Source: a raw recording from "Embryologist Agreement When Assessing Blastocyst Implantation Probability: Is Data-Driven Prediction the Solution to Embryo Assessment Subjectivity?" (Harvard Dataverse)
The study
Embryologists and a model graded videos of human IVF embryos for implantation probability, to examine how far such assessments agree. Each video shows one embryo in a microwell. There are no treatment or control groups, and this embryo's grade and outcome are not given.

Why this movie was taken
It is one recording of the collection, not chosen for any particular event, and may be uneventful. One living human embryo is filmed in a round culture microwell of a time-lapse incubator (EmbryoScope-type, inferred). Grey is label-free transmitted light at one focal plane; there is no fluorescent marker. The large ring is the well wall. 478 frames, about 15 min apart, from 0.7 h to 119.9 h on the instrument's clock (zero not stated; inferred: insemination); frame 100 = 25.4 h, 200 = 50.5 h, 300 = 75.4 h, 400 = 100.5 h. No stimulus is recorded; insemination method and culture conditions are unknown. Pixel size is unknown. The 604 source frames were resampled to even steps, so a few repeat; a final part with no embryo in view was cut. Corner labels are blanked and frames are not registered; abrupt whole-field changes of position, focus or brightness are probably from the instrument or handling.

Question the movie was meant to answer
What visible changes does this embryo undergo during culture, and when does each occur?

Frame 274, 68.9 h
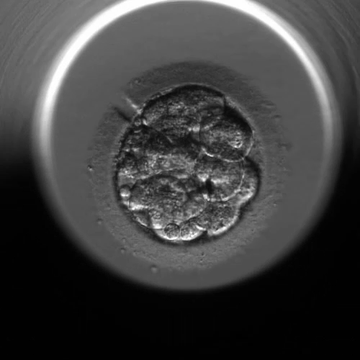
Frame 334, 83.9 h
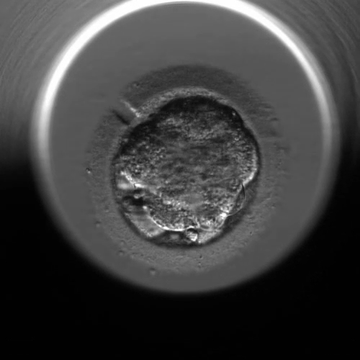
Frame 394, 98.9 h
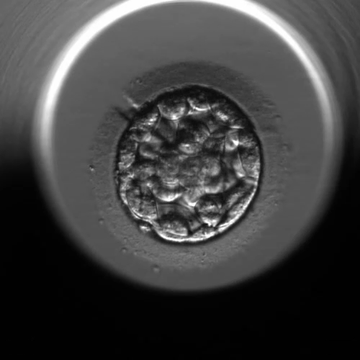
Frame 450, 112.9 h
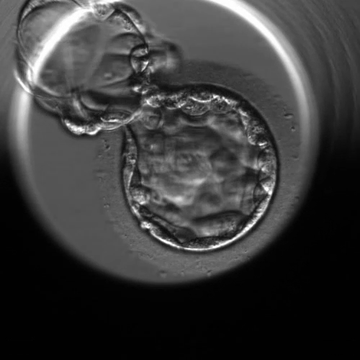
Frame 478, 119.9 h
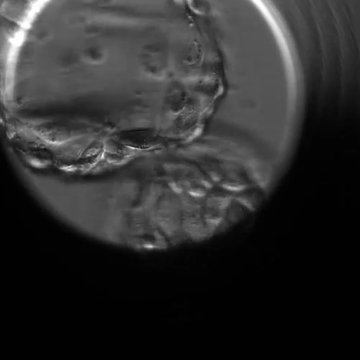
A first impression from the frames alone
The escaped vesicle contracts three times at roughly three-hour intervals while the part inside the zona stays filled. My notes record abrupt falls in vesicle cross-section near 104, 106.7 and 109.7 h, of about a third, a quarter and a seventh, each followed by refilling. The intervals are similar and the losses become smaller. On the contact sheets the part inside the zona is still pressed against its coat at 106.2 h and at 109.7 h, just after the third contraction. In an ordinary blastocyst collapse the trophectoderm draws away from the zona. That the inner part stays filled suggests (inference) that the vesicle leaks or contracts as a partly separate compartment, with cells or unmerged cavities at the neck limiting flow. Alternatively, fluid may be squeezed back inside. Shrinking losses could mean that the junctions strengthen or that the neck widens. Three events are too few to claim a rhythm.

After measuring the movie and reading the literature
Hatching embryo's outer bubble deflates alone, repeatedly
In one human embryo, the bubble that pushed out through a hole in its coat suddenly shrank five times in about eight hours while the part still inside the coat did not measurably shrink, a behaviour already described in mouse embryos hatching in a figure-of-eight shape.

Untested first: no tracer or multi-plane data exist here, so where the fluid goes and what opens the wall are inferred.

A human blastocyst escapes through a hole in its coat at about 100 h. A line across the coat appears at the 68.9 h shift, suggesting a laser opening (inference from the supplied sheets). A fluid-filled bubble grows outside, joined by a narrow neck.

The three reported contractions are real: 24%, 24% and 15% of outlined area lost between single frames (414→415, 424→425, 436→437), the wall thickening and buckling. The proposed pattern is not. Two more drops follow, 25% and 29%, at shorter intervals of 1.0 and 1.5 h, so neither a three-hour rhythm nor shrinking losses survives. Areas come from one set of hand outlines; automatic segmentation failed, and a caliper agreed at 4 of 5 drops but also jumped falsely.

The key contrast holds at 5 of 5 drops in this embryo. The inner radius, about 76 px, changed by -0.10 px on average, no different from 42 other frame steps (SD 0.48, p = 0.62). The same fit does follow the cells when a gap is visible earlier.

Could the imaging produce it? Each view is one focal plane, so a tilt or shape change could alter the area. Focus and brightness do not jump, and at the largest drop the embryo moved 14 px while the well wall stayed still; movement was seen at 3 of 5. The source was resampled to 15-minute steps, which limits timing but cannot create a buckled wall; no averaging was applied.

If all lost fluid had gone inside, the radius should have grown by 1.2 to 6.5 px. Allowing for outline error, that is excluded for 2 of 5 drops and open for 3; one frame after 424→425 the radius was 1.33 px up, near the 1.4 px expected. Leakage to the medium is the best reading, about 75%. Rapid refilling counts against a sealed neck.

JBRR_568, the only other opened embryo with a hernia, shows two such drops, with its inner part against the coat though perhaps 1-3% smaller. Two embryos without hernias cannot test it. No claim is made beyond these two embryos.

The record does not mention this; the paper was not found. PMC5383253 already describes outer-only, repeated collapse in 64 of 74 figure-of-eight mouse blastocysts, with none inside, and says human recordings show it. What remains is a measured human example: sound, but ordinary.

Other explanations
(1) Fluid squeezed back inside. For: radius rises over the pre-drop value one frame after two drops (+0.52 at 416, +1.33 at 426), the second close to the 1.4 px expected, although the hernia had by then largely refilled. Against: no significant rise at any of 5 drops; excluded as full explanation for 2 of 5, open for 3. About 8%.
(2) Active contraction of the hernia wall that drives the leak. For: thickening and buckling. Against: passive deflation looks the same; no marker. About 10%.
(3) Tilt, focus, out-of-plane shape change or handling. For: one plane only. Against: no focus or brightness jump, buckling seen, embryo moves relative to a still well at 446→447, and JBRR_568 repeats it. About 5% as the whole cause; partial contribution to the area figures is likely.
(4) A sealed outer compartment: cannot tell; fast refilling speaks against it. About 2%.
(5) Three-hour rhythm with strengthening junctions: refuted by drops 4 and 5.

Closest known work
Nearest: PMC5383253 (opened). Mouse time-lapse; defines 'outside collapse' in '8'-shaped hatching (area loss of at least 50%): 64/74 embryos, median 2 (IQR 1-4), inside collapse 0/74. States that earlier human recordings show the behaviour, and proposes flow from the inside to the unresisted outside part with repeated expansion and collapse. Same: repeated collapse of the outer part only. Differs: mouse; larger threshold (ours 15-29%, so none would count as collapse there); no frame-by-frame inner radius or backflow test in the passages read.
PMC6334947 (opened): contractions of thawed human blastocysts, 78.6% of expanded ones, mean 2.0; outer and inner parts not separated in the passages read.
PMC6993166 (opened): human contractions, with and without assisted hatching; attributes them to fluid leaving through weak tight junctions.
PMC5760060 (opened): human 8-shaped blastocysts after day-3 laser opening; hernia not measured in the passages read.
PMC7169924, PMC13025827 (not opened, abstracts only): outcomes after herniation.
Left as new: only a measured human example and the bound on backflow for two drops.

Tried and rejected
Automatic background-difference segmentation of the hernia leaked onto the well wall. Automatic top-margin caliper: 4 of 5 drops, missed the first, false jumps. First inner-contour fit snagged on upper cells and shifted centre; replaced by a lower-arc fit. Three-hour rhythm and shrinking losses: rejected. Full backflow: rejected for 2 of 5 drops only (an earlier draft gave it more generally). Tilt or focus as sole cause: judged unlikely, not excluded by one plane. The hernia leaves the field after about frame 450, so later drops cannot be counted.

